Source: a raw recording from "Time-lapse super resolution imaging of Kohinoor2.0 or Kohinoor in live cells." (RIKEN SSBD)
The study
The dataset holds live-cell super-resolution imaging with the photoswitchable green fluorescent protein Kohinoor and its engineered variant Kohinoor2.0, on a SPoD-OnSPAN microscope, which reconstructs images from polarization-modulated exposures at about 1 W/cm2.

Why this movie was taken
It is one of eight short actin series comparing the two proteins, four cells each, chosen for similar mCherry expression. This is a Kohinoor (reference protein) cell: live COS7 expressing mCherry-P2A-LifeAct-Kohinoor. Greyscale is reconstructed LifeAct-Kohinoor on actin filaments; mCherry is not shown. No drug or stimulus is recorded. Excitation and on-switching use 488 nm, off-switching 405 nm. Each image is computed from 18 exposures taken in 6 s. The cell was imaged every 3 min, but the file holds only selected time points; two of its seven images were left out. The 5 frames shown are inferred, not recorded, to be 1 h apart, so single filaments cannot be reliably followed. Single panel, part of a cell, 10.2 µm field, 0.02 µm per pixel. Contrast is fixed (gamma 0.55) and shared by all eight cells, with no added bleach or drift correction: any brightness difference may reflect bleaching, focus or actin. Stationary bright specks may be camera artefacts.

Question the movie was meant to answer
How do the brightness and visible pattern of LifeAct-Kohinoor-labelled actin compare between time points during repeated super-resolution imaging?

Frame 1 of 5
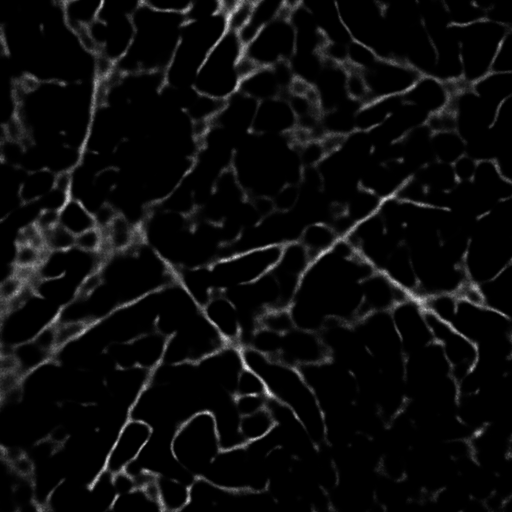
This COS7 cell holds its actin in a sparse branching network of bundles, with no thick parallel stress fibres in this part of the cell. LifeAct, a short peptide, binds actin filaments reversibly and carries Kohinoor onto them, so signal reports filament density multiplied by how much fluorescent probe remains. P2A releases mCherry as a separate protein, which serves only as an expression reference. In cells generally, filaments grow at their barbed ends, are branched by Arp2/3, bundled by crosslinkers, pulled by myosin II and severed by cofilin, so a network can keep its overall architecture while its subunits are replaced within minutes.

At this starting point the probe resolves long straight bundles converging on brighter nodes, where several bundles probably overlap or are crosslinked. Thin curved strands and closed loops hang between them, and hazier patches of fine mesh look like dense cortical actin that is only partly resolved. Gaps of one to two micrometres contain little detectable filament, though faint actin there could fall below the display range.

Repeated imaging now tests whether Kohinoor keeps reporting this network through many on-off cycles. Bleaching should dim all structures together, whereas remodelling should rearrange bundles and nodes; exchange with unbound LifeAct could partly offset bleaching.

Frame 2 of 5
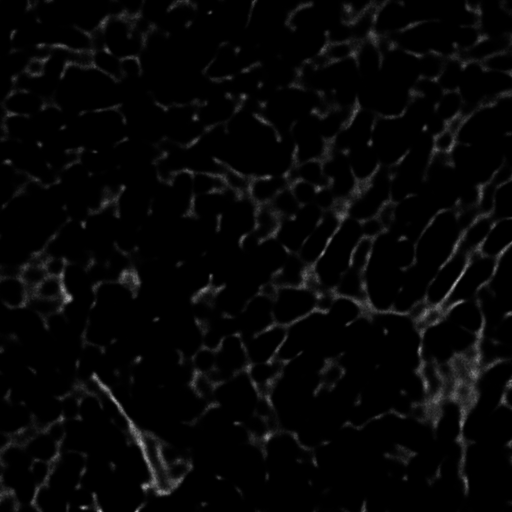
Nearly all of the visible actin network has been replaced: the long bundles and bright nodes of the first frame are gone, and a thinner, more broken mesh of short strands occupies the field, with open gaps at least as wide as before. Bleaching could dim the old bundles but could not put new ones elsewhere, so remodelling, cell or stage movement, or a shifted focal plane must contribute. A small sideways shift alone does not bring the two patterns into line. Over the inferred hour, actin turnover is amply fast for this; in the HeLa cortex, filament arms regrow at about 60 nm per second [PMC5316839].

Actin is not uniformly thin. One stout straight bundle nearly 3 µm long ends in a small fan-shaped foot, perhaps an adhesion. Across the field from it, several slimmer strands run roughly parallel and converge on a cross-strand beside a hazy dense patch, probably unresolved cortical mesh; such alignment could reflect local tension.

Total displayed LifeAct-Kohinoor signal has fallen to about a third. Probe bleaching probably contributes, but fewer filaments per bundle or poorer focus would look similar. Some isolated fragments may be continuous strands whose faint stretches fall below display range.

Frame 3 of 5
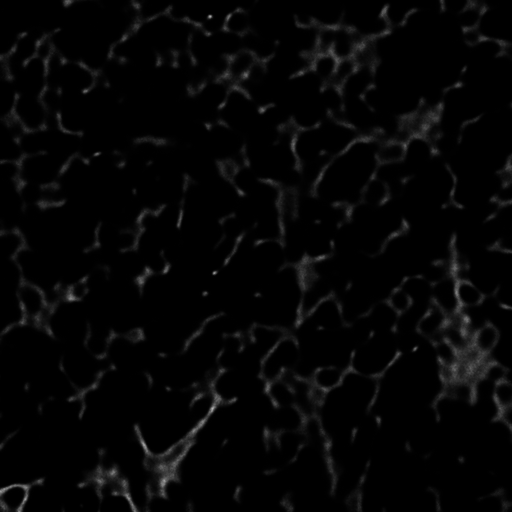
The cell keeps turning over its fine actin, but some denser assemblies seem to hold their place. The roughly parallel strands of the previous frame have gone, leaving short fragments, forks and small closed loops with openings about 0.2 to 0.45 µm wide. The hazy patch they bordered remains in nearly the same region, now more compact and fringed by loops. Dense crosslinked cortex can outlast its own subunits because filaments are replaced within it, though a patch re-formed nearby would look the same.

The fan-shaped foot also has a counterpart close to its old position, now joined by two diverging arms instead of one stout bundle. If it is an adhesion, as guessed earlier, the cell may have kept the anchor and rebuilt the bundles pulling on it. The match in shape is loose, but weaker overlaps elsewhere also favour the same unshifted position, so a large stage shift is unlikely to be the main cause of this interval's changes.

LifeAct-Kohinoor dims unevenly: total signal falls by about a fifth and the zone of parallel strands loses half, while the foot and the patch keep almost all of theirs. A bright loop near the foot is new. Uniform bleaching alone would not do this, although it could push thin strands below display range.

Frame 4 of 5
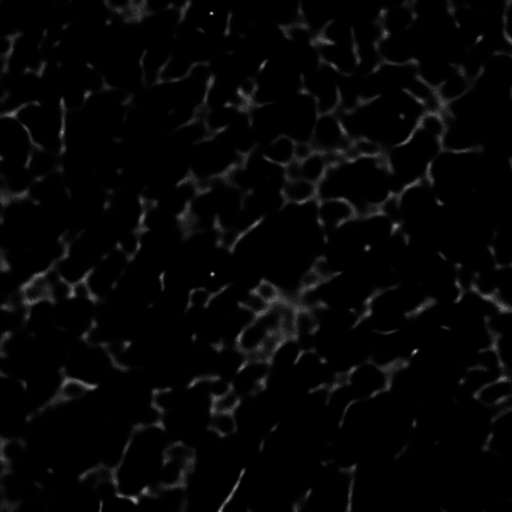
The cell has now lost even its denser assemblies. The compact hazy patch and the fan-shaped foot, which had seemed to hold their places, are gone, and only loose loops and thin strands occupy those sites. If they were a lasting cortical patch and an anchor, neither lasted through this interval.

Meanwhile actin has gathered where it was sparse: a connected chain of closed cells about 3.5 µm long, with openings from roughly 0.3 to 1.4 µm, now stands beside a new hazy mesh about 2 µm across. The chain was not wholly new: a curved strand seen in the previous frame lies along the rim of its largest cell, so the cell probably built onto surviving actin. Local Arp2/3-branched assembly with crosslinking could extend such a strand into a mesh while cofilin dismantles the old one. Because this strand and weaker overlaps elsewhere still match without any shift, large sideways movement of the cell is unlikely; a focus change could still bring a different layer into view.

LifeAct-Kohinoor shows no further field-wide dimming, and signal in the area of the new mesh has roughly tripled, so enough switchable probe remains to report fine actin. Bleaching may continue, masked by denser actin or better focus.

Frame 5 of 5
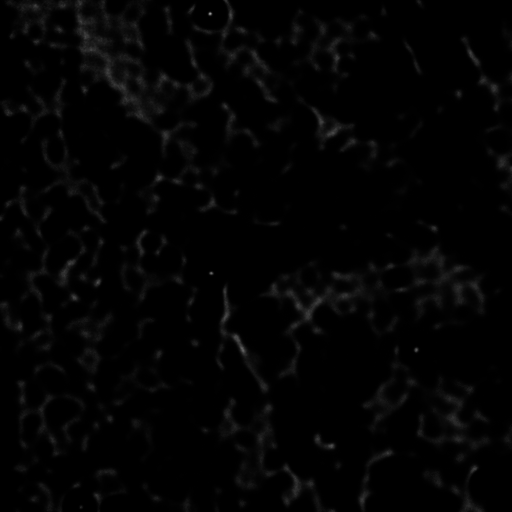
The chain of closed actin loops has disappeared from view, leaving a gap about 5–6 µm wide and 2 µm high with only faint scraps of filament. Its signal has fallen to about a seventh while the field as a whole kept over a third, so uniform bleaching alone cannot explain the loss. The mesh beside the chain has also gone; a thin, kinked bundle now runs close to its former site. New hazy lattices appear, one bordering the gap and another where actin had been sparse, and in the latter LifeAct-Kohinoor rises almost threefold against the general decline. Severing with Arp2/3-driven regrowth could redistribute cortical actin this way, perhaps helped by myosin II pulling the mesh aside, but cell movement or a different focal plane would look similar. The lattices' fine texture, spaced about 0.35–0.4 µm, may owe something to image reconstruction, because another cell shows a similar honeycomb in faint background.

Most remaining strands carry less LifeAct-Kohinoor signal than before, and even the new lattices are dim. That fits cumulative bleaching, although thinner bundles or poorer focus could contribute. Kohinoor still reports thin bundles and strands at the end, with about a tenth of the starting signal; because the pattern changes each time, that loss cannot be assigned to bleaching alone.

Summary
LifeAct binds actin filaments reversibly, so Kohinoor signal depends on both local filament density and how much working probe remains. At the start, the COS7 cell holds long branching bundles that meet at bright nodes, with finer loops and hazy mesh between them. By the second frame (about 1 h; all times are inferred), most of these bundles are gone and a thinner, more broken mesh occupies the field. At about 2 h the strands are more fragmented, while a dense patch and a fan-shaped foot have counterparts near their earlier sites. Neither is recognisable at about 3 h, when a chain of closed loops has appeared, partly along a strand already present. By about 4 h a gap has replaced that chain and dimmer lattices lie elsewhere. In other cells, polymerisation, branching, crosslinking, myosin pulling and severing renew cortical actin within minutes, so such rearrangement is plausible. Weak but consistent overlaps make a large sideways shift unlikely between frames 2 and 4; movement between frames 1 and 2, and a focus change at any step, remain possible contributors.

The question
The movie answers partly. Under shared contrast, total displayed LifeAct-Kohinoor signal falls to about 34%, 27%, 28% and 10% of its starting value in frames 2 to 5 (after undoing the display gamma; signal below the display range is lost, so these are approximate). The decline is uneven: steepest between frames 1 and 2, absent between frames 3 and 4, then renewed in frame 5. It is also uneven in space, with single assemblies keeping or gaining signal while the field dims. The visible pattern differs at every time point, from long bundles (frame 1) to finer mesh, fragments and loops (frames 2–5). Thin bundles and strands are still reported in frame 5. The movie cannot say how much of the dimming is bleaching, because actin content and focus may also have changed. Cells differ widely: the other three Kohinoor cells end at about 13%, 45% and 78% of their starting signal, and the two Kohinoor2.0 cells examined end at about 68% and 117%. This direction favours Kohinoor2.0, but the numbers are too few and too overlapping to rank the proteins here.

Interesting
First, the long converging bundles of frame 1 never return as a network. The cell may have lost contractile tension, perhaps through light stress, or focus may have moved to another cortical layer. The loss from view is clear but its cause is not. LifeAct itself competes with cofilin and myosin for actin [PMC7717565], so the probe could alter turnover too. Unilluminated control cells, z-stacks and myosin II labelling would test this.

Second, small closed loops recur in every frame. Most openings are about 0.2–0.5 µm wide; wider ones, up to about 1.5 µm, are clearest in frames 1, 2 and 4. The cortex may favour a characteristic mesh size, or actin may surround vesicles or membrane folds. But hazy areas in several frames share a texture of about 0.3–0.4 µm, a similar honeycomb fills faint background in another Kohinoor cell, and one ring in frame 5 is centred on a stationary camera speck, so some small loops may be made by reconstruction. Membrane labelling, Arp2/3 inhibition and electron microscopy could separate these.

Third, a star-shaped focus about 1 µm across with short radiating arms appears in frame 4. It resembles the actin asters of HeLa cortex, which depend on Arp2/3 rather than myosin [PMC5316839], but this is a tentative reading of a single time point. Imaging every few seconds with formin, Arp2/3 or myosin perturbation would show whether such foci nucleate or gather filaments.

